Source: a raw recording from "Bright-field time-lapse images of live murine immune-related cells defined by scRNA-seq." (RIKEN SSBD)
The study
The depositors filmed single live mouse cells in bright field, then isolated each with an automated cell picker and assigned its type by single-cell RNA sequencing. One set covers three cell lines (T cell, leukemia, hematopoietic progenitor); the other covers primary peripheral blood mononuclear cells (CD4+ T, CD8+ T and B cells).

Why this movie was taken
It is one of many single-cell recordings in the primary blood set, made to pair live images with a sequencing-defined cell type. This cell was typed as a CD4+ T cell. Imaging was greyscale transmitted light in one focal plane (Nikon Ti2-E, 20x objective). There is no reporter; brightness is optical contrast and depends on focus. The 30 frames are 1 min apart, 0 to 29 min. The field is a 32 x 32 µm crop, enlarged 4x (bicubic) to 0.08 µm per pixel, so fine detail is limited; contrast is fixed and no frames were dropped or averaged. The crop appears to be re-centred on the cell (inferred), so travel across the dish cannot be read. No treatment, stimulus or control is recorded; medium, temperature and substrate are unknown.

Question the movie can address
What do the outline, size and internal texture of one live CD4+ T cell look like over 29 min, and do they change?

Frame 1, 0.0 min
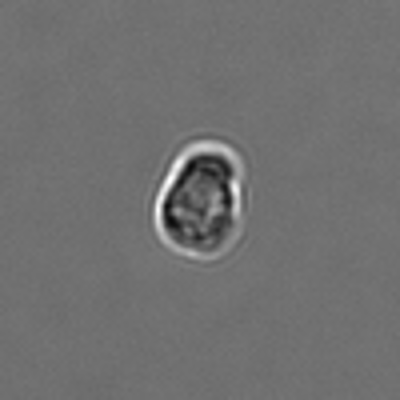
This small CD4+ T cell is out of round, which suggests that its actin cortex is unevenly tensed or pushing outward rather than holding it as a resting sphere. Its body is pear-shaped, roughly 6 by 8 µm inside the bright refractive rim, with a shallow notch on one flank that sets off the narrower end. The continuous, sharp edge fits an intact membrane, and the size fits a small blood lymphocyte rather than an enlarged, activated blast.

In such cells the nucleus typically fills most of the volume, leaving a thin shell of cytoplasm with a few mitochondria and vesicles. Beneath the membrane, actin and myosin II set the shape; T cells that polarise usually extend an actin-rich front and trail a contractile uropod containing the centrosome and many organelles. Here the broad end is more coarsely mottled and the region toward the narrow end smoother, perhaps organelles behind a nucleus, but without labels I can't assign either or call a front and rear.

The movie asks whether this shape and texture hold or remodel over 29 min without a recorded stimulus. One frame cannot separate active polarity from a passive or tilted shape, and the probably re-centred crop hides migration, so shape change will be the main evidence.

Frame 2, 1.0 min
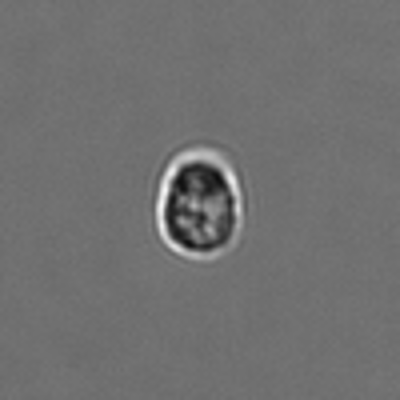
The T cell has drawn in its narrower end and smoothed its flank within a minute, so its outline is not fixed; the simplest reading is a cortex that is actively adjusting its tension. The notch is gone and the body is now a compact egg, shortened from about 8 to 7 µm while its width stays near 5.5 µm. Since lymphocytes don't normally lose that much volume in a minute, the cell has probably moved material into the unseen depth, as it would if actomyosin rounded up a protruding region while the cytoplasm was conserved.

The interior has only partly rearranged: the smooth area toward the narrow end has given way to darker material, while bright patches across the middle and broad end keep roughly similar places. Nucleus and organelles may have shifted with the contraction. A weakly attached cell tilting slightly, or a small focus change, could also produce both the new texture and the shorter profile, but a large roll looks less likely. The edge remains continuous, with no bleb or sign of rupture.

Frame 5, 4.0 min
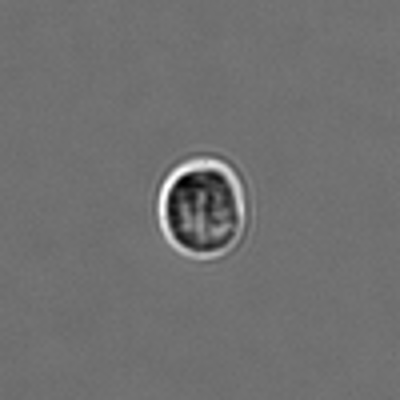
The T cell has drawn one end into a taper and then lost it, so its outline keeps changing rather than settling. By 2 min the narrow end had tapered to a blunt point, with a paler, blurred edge on one shoulder, and at 3 min the cell was a teardrop. Its length stayed near 7 µm while the broad end widened to about 6.3 µm, so the taper came from cytoplasm being redistributed rather than from the tip advancing. Only in the next minute did the cell shorten, rounding to a smooth body of about 5.8 by 6.6 µm.

The taper's return at the same end favours a persistent cortical asymmetry over random rolling, though tilt remains possible. Probably cortical tension narrows that end, or local actin growth supports its tip, and myosin II contraction then draws it in. The pale shoulder could be a thin, cytoplasm-filled protrusion or membrane out of focus, and the data can't say whether this end is a front or a uropod.

The mottled interior is rearranged at each step, so nucleus and organelles are probably displaced with the cortex. The cell's edge stays intact throughout.

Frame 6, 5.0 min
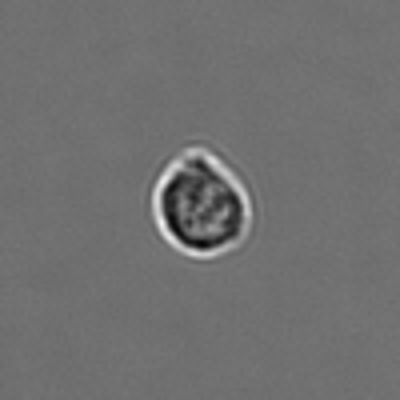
The T cell has left its rounded state within a minute and pushed out a tapered tip again, so the compact form at 4 min was another brief pause. One end now comes to a blunt point with straightened flanks. The body inside the rim has also grown in both directions, from about 5.8 by 6.6 to 6.3 by 7.3 µm. Swelling that fast is unlikely, so cytoplasm has probably come out of the depth as the cell flattened. The slightly dimmer rim would fit a lower edge, although a focus shift or tilt could mimic part of this.

A pale band sets the small tip apart from a rounder, finely mottled body. Possibly the nucleus stays in the body while cytoplasm fills the tip, as when cortical pressure or actin growth advances a local patch. A second, fainter bulge breaks the outline on one side of the broad end, so cortical remodelling may not be confined to the tip.

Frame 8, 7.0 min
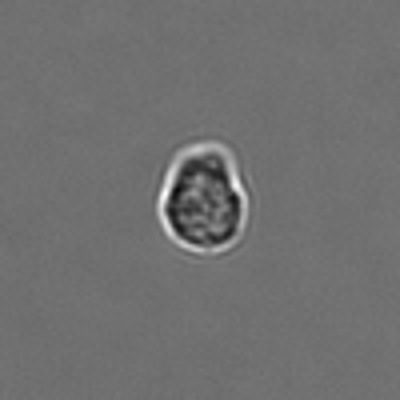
The T cell has replaced its pointed tip with a broad, blunt lobe in two steps, so the protrusion was rebuilt rather than simply lengthened. By 6 min the tip had been absorbed into a rounded end, shortening the body only slightly, from about 7.3 to 7 µm, while a sharp notch cut into one flank, the same one that was notched at 0 min. A minute later the narrow end had advanced again to about 7.4 µm, with the notch shallower but still marking where lobe meets body.

An indentation that persists while the end reshapes suggests a local band of cortical tension, perhaps actomyosin, with cytoplasm pushed forward past it. It could equally be a fold between two bulges: at 6 min the flank just behind the notch swelled outward with a thin, dim rim, supporting the second bulge suspected at 5 min.

The lobe now holds a small pale spot ringed by darker material, possibly a vesicle, so organelles may be entering it. The nucleus probably remains in the mottled body, but its boundary isn't resolved.

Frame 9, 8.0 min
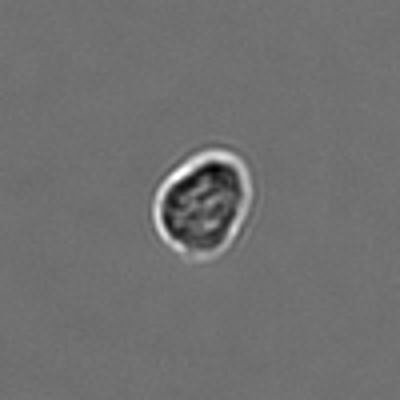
The T cell has broadened its blunt lobe into a rounded end and may be starting a bulge at the opposite end, so outward movement is not confined to one pole. It has not shortened: the body is now a slanted oval of about 7.3 by 5.6 µm, its long axis tipped by some 20° and its other flank flattened. The notch has smoothed out, so any contractile band there was short-lived.

At the formerly broad end, the sharp rim breaks off at a small step and continues as a paler, outwardly displaced edge. Perhaps the cortex has weakened or detached there and cytoplasm is pushing out a low bleb, or actin is extending a thin sheet; membrane lifted out of focus would look similar. Rupture is unlikely, because the interior keeps its strong contrast.

Slanted bands have replaced the mottling, and the lobe's pale spot can't be followed. Organelles probably moved with the cortex, but a roll or turn of the whole cell could explain both the tilt and the new texture.

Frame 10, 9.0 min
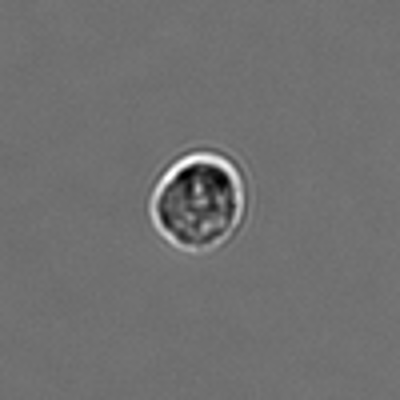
The T cell has rounded up and absorbed the small bulge at its formerly broad end, so that bulge was brief and did not become a new leading end. The step in the rim is gone, and the edge there is now smooth and continuous, though thinner and dimmer than elsewhere. In cytotoxic T cells made to bleb by partial loss of Arp3, a bleb expands in about 20 s and retracts in about 30 s (PMC7028084), as actin and myosin II rebuild the cortex beneath the membrane. A cycle that short would fit here and could be missed between frames, but a thin sheet being withdrawn, or membrane returning to focus, would fit too.

The body inside the rim has shortened from about 7.3 to 6.6 µm, with its width near 5.9 µm. More even cortical tension has probably pulled it toward a sphere, with cytoplasm moving into the depth. Dark patches near the former lobe and bright grains toward the other end have replaced the slanted bands, so the contents have shifted again or the cell has turned.

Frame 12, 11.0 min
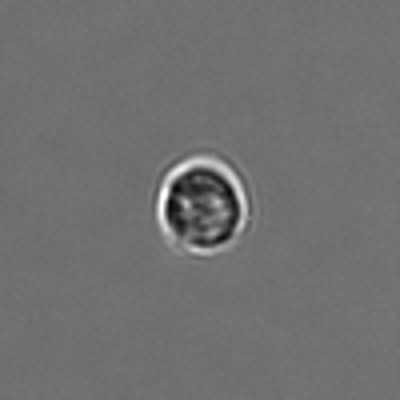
The T cell stays compact for two more minutes, its longest rounded spell so far, but its edge now seems to be loosening again. At 10 min it was a smooth oval of about 5.6 by 6.6 µm with an unbroken rim, including the stretch that had been thin and dim, so the cortex had probably finished re-forming there. By 11 min the body is slightly shorter and rounder, about 5.8 by 6.4 µm.

At one corner of the formerly broad end, the rim now breaks and a pale, blurred edge sits just outside it. It resembles the bulge at 8 min. That recurrence suggests a cortex prone to local weakening or actin-driven spreading at this end, making a low bleb or thin sheet the leading guesses, though defocused membrane remains possible. The rest of the body hardly deforms.

The interior rearranges each minute even while the outline holds, which favours rolling or internal stirring over simple dragging of organelles by the cortex.

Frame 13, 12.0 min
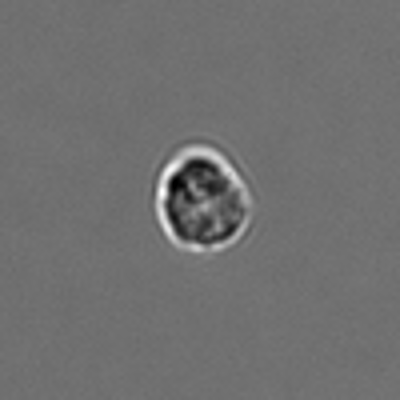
The T cell has ended its rounded spell and is protruding again, but the weak spot has shifted: the break at the broad end's corner has closed, and the opposite flank now bulges into a blunt angle. The rim over that angle is thin and dim, and the contents beneath are pale and finely grained. Probably cytoplasm has moved into a low bulge where the cortex loosened or actin pushed outward, though tilt or defocus could contribute.

The originally narrow end has also advanced and tapered, with a slight dent on the flank away from the bulge. Inside the rim, the body has grown from about 5.8 by 6.4 to 6.3 by 7 µm, again more like flattening than swelling.

Dark material now crowds the narrow end, leaving the broader half paler. That could be organelles gathering beside the nucleus or a turned cell. Corner, flank and narrow end have all changed within a minute, so loose spots come and go around the edge. The narrow end itself has kept within about 30° of its starting direction, which argues that some axis persists beneath this local remodelling.

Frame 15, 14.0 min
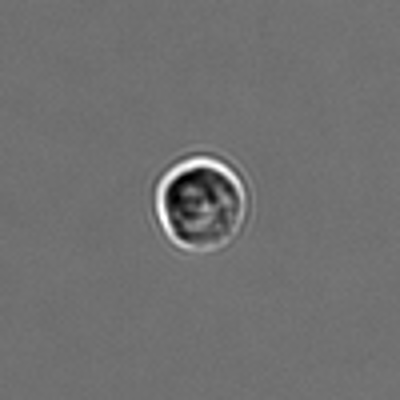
The T cell has finished another cycle of protrusion and rounding in two minutes, and its broad end loosened again on the way. By 13 min the angular flank bulge had been absorbed and the body had lengthened into a blunt, tapered form of about 6 by 7.3 µm. At the broad end the rim stepped and a pale edge sat just outside it, as at 8 and 11 min. A third appearance suggests that this end is especially prone to such loosening, probably through low blebs or thin actin-driven sheets.

By 14 min the step is gone and the cell is nearly round, about 6 µm across. The brighter rim around the narrow end fits a taller, steeper edge as cortical tension gathers cytoplasm upward, though a focus shift could contribute. The rim stays thin and dim from the broad end up the formerly bulging flank. The cortex may still be uneven there, but that side has been the dimmer one in most frames so far, so a steady tilt or an optical asymmetry is at least as likely. Curved pale bands replace the grainy texture, again fitting displaced organelles or a turned cell.

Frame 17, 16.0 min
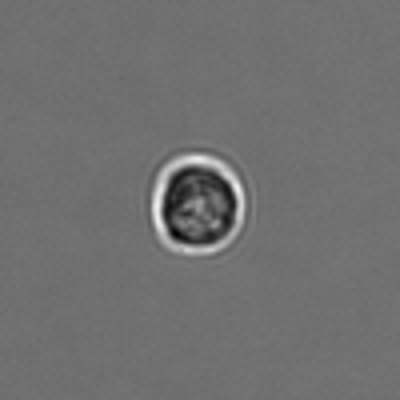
The T cell has moved back toward a compact, evenly bounded body after a brief deformation. By 15 min the thin rim from the broad end up the formerly bulging flank had thickened, while the cell became a slanted oval of about 5.9 by 6.7 µm with a shallow dip between that flank and the narrow end. A minute later the dip had filled out, leaving a rounded body of about 6 by 6.5 µm inside the rim. More even actomyosin tension would do this, with cytoplasm flowing back beneath the dip. The flank's stronger rim could mean a reinforced cortex, or simply a less tilted cell.

The profile is still about a tenth larger in area than when the cell was nearly round at 14 min, so it has not drawn up as far. A wider, softer rim has tended to accompany broad profiles in this cell, so the one seen now fits a slightly lower body or a small focus shift rather than steeper sides.

A dark band now lines most of the periphery around paler, mottled contents. A short dark streak beside a pale central patch seems to persist through these minutes, so the contents may not be reshuffled every minute as I suggested at 11 min, and a large roll here looks less likely.

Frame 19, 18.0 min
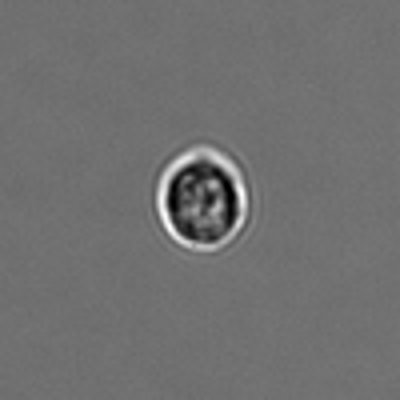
The T cell broke its compact state with a one-sided bulge, reabsorbed it within a minute and narrowed at one end instead, so the even edge of 16 min was brief. At 17 min one flank swelled behind a sharp dent, on the same side that was notched at 0, 6 and 7 min; the rim over the bulge was thin and dim, while the nearby end began to narrow. Probably cytoplasm was pushed into a low bleb where the cortex was weak, or actin pushed a thin lobe outward. The dent's return to one flank suggests a lasting local difference in the cortex there.

By 18 min bulge and dent are gone, and that end has sharpened into a small peak. The body inside the rim is now about 5.6 by 6.7 µm, slimmer and slightly longer than at 16 min. Contraction along the flanks could be squeezing cytoplasm toward the peak, but local actin growth would also fit.

A dark central streak and the pale patch beside it stay in similar positions from 17 to 18 min, so the edge probably remodelled around relatively steady contents, and a large roll over that minute is less likely.

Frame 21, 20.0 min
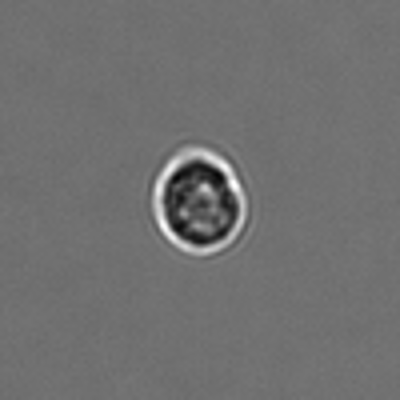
The T cell drew in its small peak and rounded up, then began protruding again within a minute. By 19 min it was about 5.8 by 6.4 µm, with a flattened stretch of edge opposite the former peak, so cortical tension had probably become more even.

At 20 min the body has lengthened to about 6.8 µm, and a blunt taper has returned at the peak's end. A shallow dent now kinks one flank, with a thin, dim rim bulging gently behind it. The dent sits where it did at 17 min, on the flank also notched at 0, 6 and 7 min, which suggests that the cortex repeatedly tightens locally beside a softer patch that cytoplasm or growing actin pushes outward. A fold between the tapering end and the body would look the same.

The dark streak of 17–18 min can no longer be followed by 19 min, so that steadiness was brief; displaced organelles, a partial turn of the cell or a focus change could each explain the new texture. From 19 to 20 min, however, several pale patches keep similar places while the edge changes, so deforming the edge need not reshuffle the contents.

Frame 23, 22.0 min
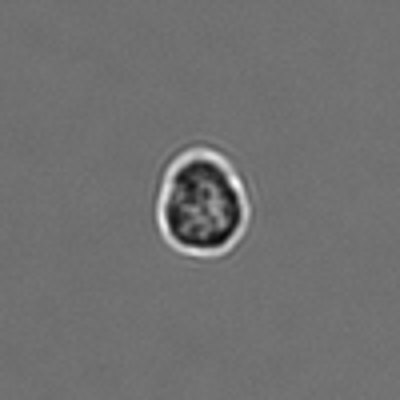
The T cell smoothed its flank and shortened, then pushed out the same end again, so its cortex seems to keep some spatial memory over these two minutes. By 21 min the dent was gone and the body was a compact egg of about 6 by 6.5 µm. At 22 min the narrow end has lengthened to about 7 µm, and the kink has returned at nearly the same place on that flank. The opposite flank is now slightly pinched too. Paired indentations would fit a local actomyosin band squeezing cytoplasm forward, and they make a simple one-sided fold less likely, though a lobe meeting a wider body would look similar.

At 21 min a dark cap lay under the narrow end, then gave way to mottled grey as that end advanced. Possibly organelles or cytoplasm moved into it, but a steeper surface, tilt or focus change could have made the cap. The broad end has flattened, with a blunt corner, while its edge stays continuous.

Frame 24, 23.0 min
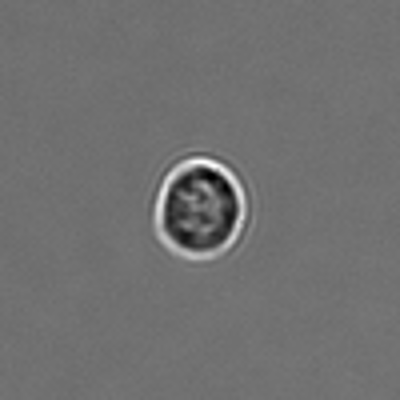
The T cell has pulled its narrow end back in and released both flank pinches within a minute, so any actomyosin band there was transient, like the earlier dents. The body inside the rim shortens from about 7.1 to 6.6 µm while its width stays near 5.8 µm, and the narrow end becomes a smooth dome. More even cortical tension has probably drawn cytoplasm upward as the protrusion collapsed, although a slight tilt could shorten the profile too.

A dark cap again lies beneath the withdrawn end, mostly toward the formerly kinked flank. It was present in the compact egg at 21 min and faint in the extended form at 22 min, but similar darkening lay under that end while it was advancing at 12 and 20 min. It therefore doesn't mark retraction, and may only show where the surface is steep or the contents are dense; focus could contribute.

The broad end has rounded on one side, leaving a blunt corner on the other, so its cortex remains uneven. Pale curved patches replace the previous texture, consistent with shifted contents or a partial turn.

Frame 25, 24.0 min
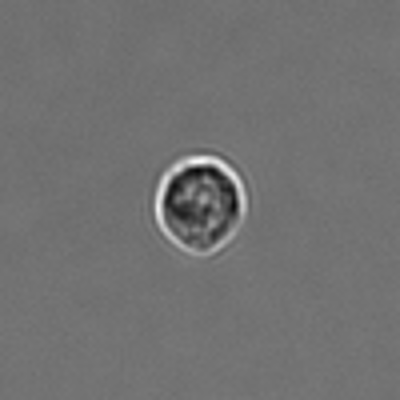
The T cell has tapered the end that used to be its broad one, so the two ends have effectively swapped shape. This is the first clear break from the direction its narrow end has held so far, and it shows that the cortex can tighten or soften at either pole. The new end narrows to a blunt point between straightened flanks, with a thin, dim rim, while the formerly narrow end is wide and flattened. The body hardly changes in size (about 6.7 by 6 µm), so cytoplasm was probably redistributed within the cell instead of being pushed out as a longer protrusion. Flank tension could be squeezing this end, or actin could be supporting its tip; the dim rim suggests a lower edge there or slight tilt.

The blunt corner seen at 23 min is gone. A modest in-plane turn could have carried it to the new tip, and the dark cap has spread in the same rotational sense, away from the formerly kinked flank. The interior gives no sign of a half-turn, which would favour reshaping. A wedge of dark material now crosses part of the middle, so contents shifted too, but no landmark is distinct enough to separate turning from remodelling.

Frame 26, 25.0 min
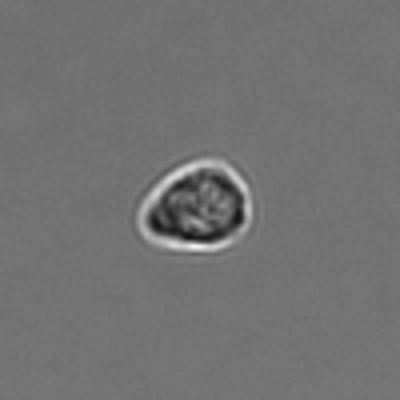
The T cell has lengthened from about 6.7 to 7.9 µm, and its tapered end, now a broad lobe, lies some 70° round from the blunt point of a minute ago. Two routes fit. The cell may have absorbed the point and extended a new lobe from an adjoining flank, or it may have turned in the plane while the taper grew into a lobe. Turning alone wouldn't explain the lengthening, so material must also have moved: cytoplasm probably flowed into a softer region, or actin growth pushed the lobe out. The body's shorter dimension stays near 5.8 µm. Where the tip had pointed there is now a flattened flank with a bright, well-defined rim, perhaps under actomyosin tension.

A dark oblique band separates the lobe from a rounder, mottled body, perhaps marking where a nucleus stays behind, though its boundary isn't resolved. Dark material also lies beneath the extended lobe, again showing that such a cap does not mark retraction. A small dent on the opposite end suggests deformation there too.

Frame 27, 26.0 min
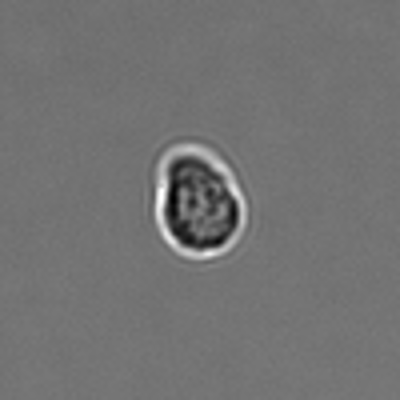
The T cell keeps its extended form, but its lobe now points almost at right angles to where it did a minute ago, so either the cell has turned as a unit or one lobe has collapsed while another grew. The body inside the rim is unchanged in size, about 7.8 by 5.8 µm. A turn explains this well: rotated by nearly 90°, the outline of 25 min matches the present one to within about 0.1 µm on average, closer than any earlier frame does. The interior gives only weak support for the same turn. If the cell did turn, the cortex may be less restless than the changing axis suggests, and the turn has brought the narrow end back to the direction it held for most of the movie.

Some remodelling has still occurred, because shallow indentations now pinch both flanks where lobe meets body, as at 22 min. Actomyosin could be squeezing cytoplasm into the lobe, or a narrow lobe may simply join a wider body. Several small dark spots have replaced the oblique band, so the nuclear boundary I suggested at 25 min now looks doubtful.

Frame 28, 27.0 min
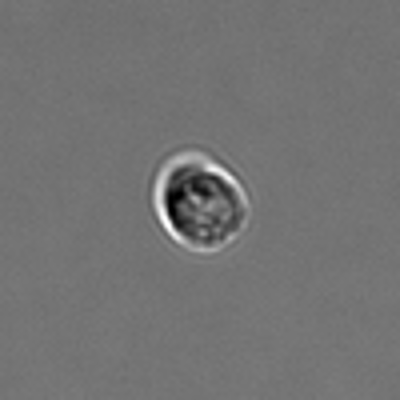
The T cell has drawn most of its lobe back into the body within a minute, ending the extended spell of 25–26 min. Along the lobe's axis its length inside the rim falls from about 7.8 to 6.7 µm, while the width across it stays near 5.8 µm. The profile loses about an eighth of its area, so the lobe's cytoplasm probably went into the depth, or into the pale edge described below, rather than sideways. Both flank pinches have gone. Actomyosin-driven retraction would fit. The bright, dark-lined flank keeps its place, but that side has been the brighter one in most frames, so it can't rule out a further turn or tilt.

Where the lobe was, the rim steps and a broad, pale edge remains outside it, perhaps a low remnant of the lobe or membrane above or below focus. Similar steps at 8, 11 and 13 min, which I read as new blebs or sheets, could therefore include withdrawing protrusions.

On the opposite side, the rim has thinned and dimmed and its dark lining has faded, as if the cortex has softened or that edge has flattened; since this is the usually dimmer side, tilt is at least as likely. A bright central grain beside a dark patch replaces the scattered spots, so the contents have shifted or partly rolled.

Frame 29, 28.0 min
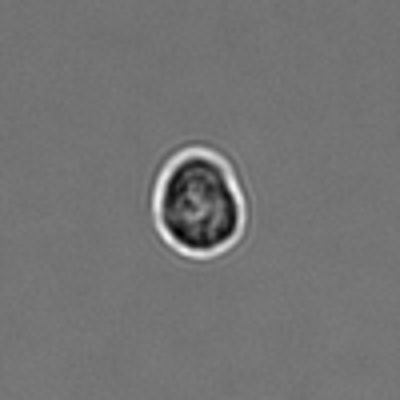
The T cell has filled out its narrow end again and rebuilt a sharp, even edge all round, so the retraction at 27 min did not lead to a rounded state. The outer boundary by the former lobe hardly moved, while darker cell contents now reach close to it and the step has closed. My reading of that pale ledge as a withdrawing remnant therefore looks less secure: it could have been a low bleb or thin sheet that cytoplasm then filled.

Inside the rim, the body is now an egg of about 7 by 5.7 µm, with a shallow dent where the step met the flank. The thin, dim side opposite has drawn in slightly and regained a bright rim and dark lining. More even cortical tension, with actomyosin steepening that side and pushing cytoplasm toward the narrow end, would fit, but the uniformly wider, softer rim also suggests a focus or height change.

The bright central grain has given way to curved pale bands around a small dark spot, so the contents have shifted or the cell has tilted.

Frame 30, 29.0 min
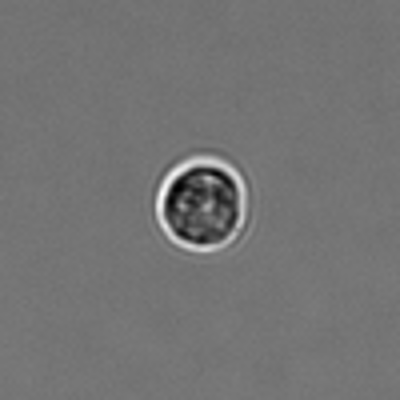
The T cell has drawn in its narrow end and rounded up within a minute, so the film ends in another of its recurring compact states. Inside the rim, the body has shortened from about 7.2 to 6.2 µm and is now about 6 µm wide, while the flank dent has filled out. More even actomyosin tension would do this, sending the retracted cytoplasm probably into the depth; tilting onto its long axis could mimic part of it.

The formerly dented flank is now slightly flattened, with a thinner, dimmer rim and a tiny nick near the broad end. The cortex may still be uneven there, but the nick is too small to call a new bulge. Bright grains replace the curved bands, so the contents have shifted or turned again.

Across 29 min, the cell repeatedly deforms and rounds without lasting enlargement or visible rupture. It forms no settled front, yet its narrow end points roughly the same way in nearly all frames, and returned there after the excursion at 24–25 min. Some weak polarity, or a tether to the dish, probably persists beneath a restless cortex, though the movie can't show whether these changes drive migration.

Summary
This CD4+ T cell keeps its small-lymphocyte size but repeatedly deforms and rounds up. Probably, actin growth or cortical pressure pushes out soft regions, while actomyosin tension draws them back. The movie shows only the shape changes; these forces are inferred.

The cell starts pear-shaped and notched, about 5.7 by 7.8 µm inside the rim (0 min), and shortens to an egg by 1 min. One end tapers at 2–3 min without lengthening, tapers again at 5 min and forms a blunt lobe at 7 min. Low edge bulges or steps appear at the other end at 8, 11 and 13 min. The cell is compact around 4, 9–11, 14, 16 and 19 min, and roundest at 14 min, with flank bulges at 12 and 17 min. The original narrow end lengthens again at 22 min, but the opposite end tapers at 24 min. A lobe reaches about 7.9 µm at 25 min, lies nearly 90° round at 26 min, back in the usual direction, and mostly withdraws by 27 min. After partial refilling at 28 min, the cell ends nearly round, about 6 µm across. No rupture or lasting enlargement is visible.

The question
The movie answers partly. It answers clearly for outline: the cell is pear-shaped at 0 min, a slanted oval at 8, compact at 16, pointed at 24 and nearly round at 29, with reversible changes between most minutes. For size, projected length varies from about 6 to 8 µm and the area inside the rim from 27 to 34 µm², with no trend. That suits a resting cell: human naive T cells average about 209 µm³, some 7.4 µm across, and roughly triple in volume on activation (PMC10225623). One plane cannot separate volume loss from cytoplasm moving into the depth. Texture changes at many steps but holds better at some (17–18 and 19–22 min). It turned over similarly in another CD4+ T cell and a B cell of the same set that stayed near-round, so it need not follow shape change; organelle movement, cell turning and focus all affect it. The nucleus is not resolved. One cell cannot define CD4+ T cells: of three others viewed, one stayed near-round, one was mostly round with brief elongated bursts, and one was strongly elongated with a knob-like end.

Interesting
1. The cell's narrow end points roughly the same way in 27 of 30 frames, and dents recur on one flank beside it (0, 6–7, 17, 20, 22, 26 and 28 min). This suggests a lasting asymmetry, perhaps weak polarity or a tether to the dish, with transient actomyosin bands at the dent; narrow lobes may simply join a wider body. My confidence is high in the recurrence and low in the mechanism. Live myosin II, F-actin and centrosome reporters, with and without myosin inhibition, would test it.

2. Edge steps recur at the initially broad end (8, 11 and 13 min), suggesting a locally weak cortex prone to blebs or thin sheets. My confidence is low to moderate: the 27–28 min step showed how ambiguous such edges are, and one side's rim is dim through most of the movie, which may be optical. Blebs in Arp3-depleted T cells last under a minute (PMC7028084), so 1 min sampling would miss many. Fast membrane and actin imaging in three dimensions would distinguish blebs from sheets or defocus.

3. The lobe's axis shifts nearly 90° between 25 and 26 min while its size is preserved, and a simple rotation reproduces the new outline closely. Whole-cell turning seems likelier than rebuilding, but the interior supports it only weakly, so my confidence is moderate. Nuclear and centrosome labels imaged every few seconds, with uncropped positions, would test this and show whether deformation drives migration.

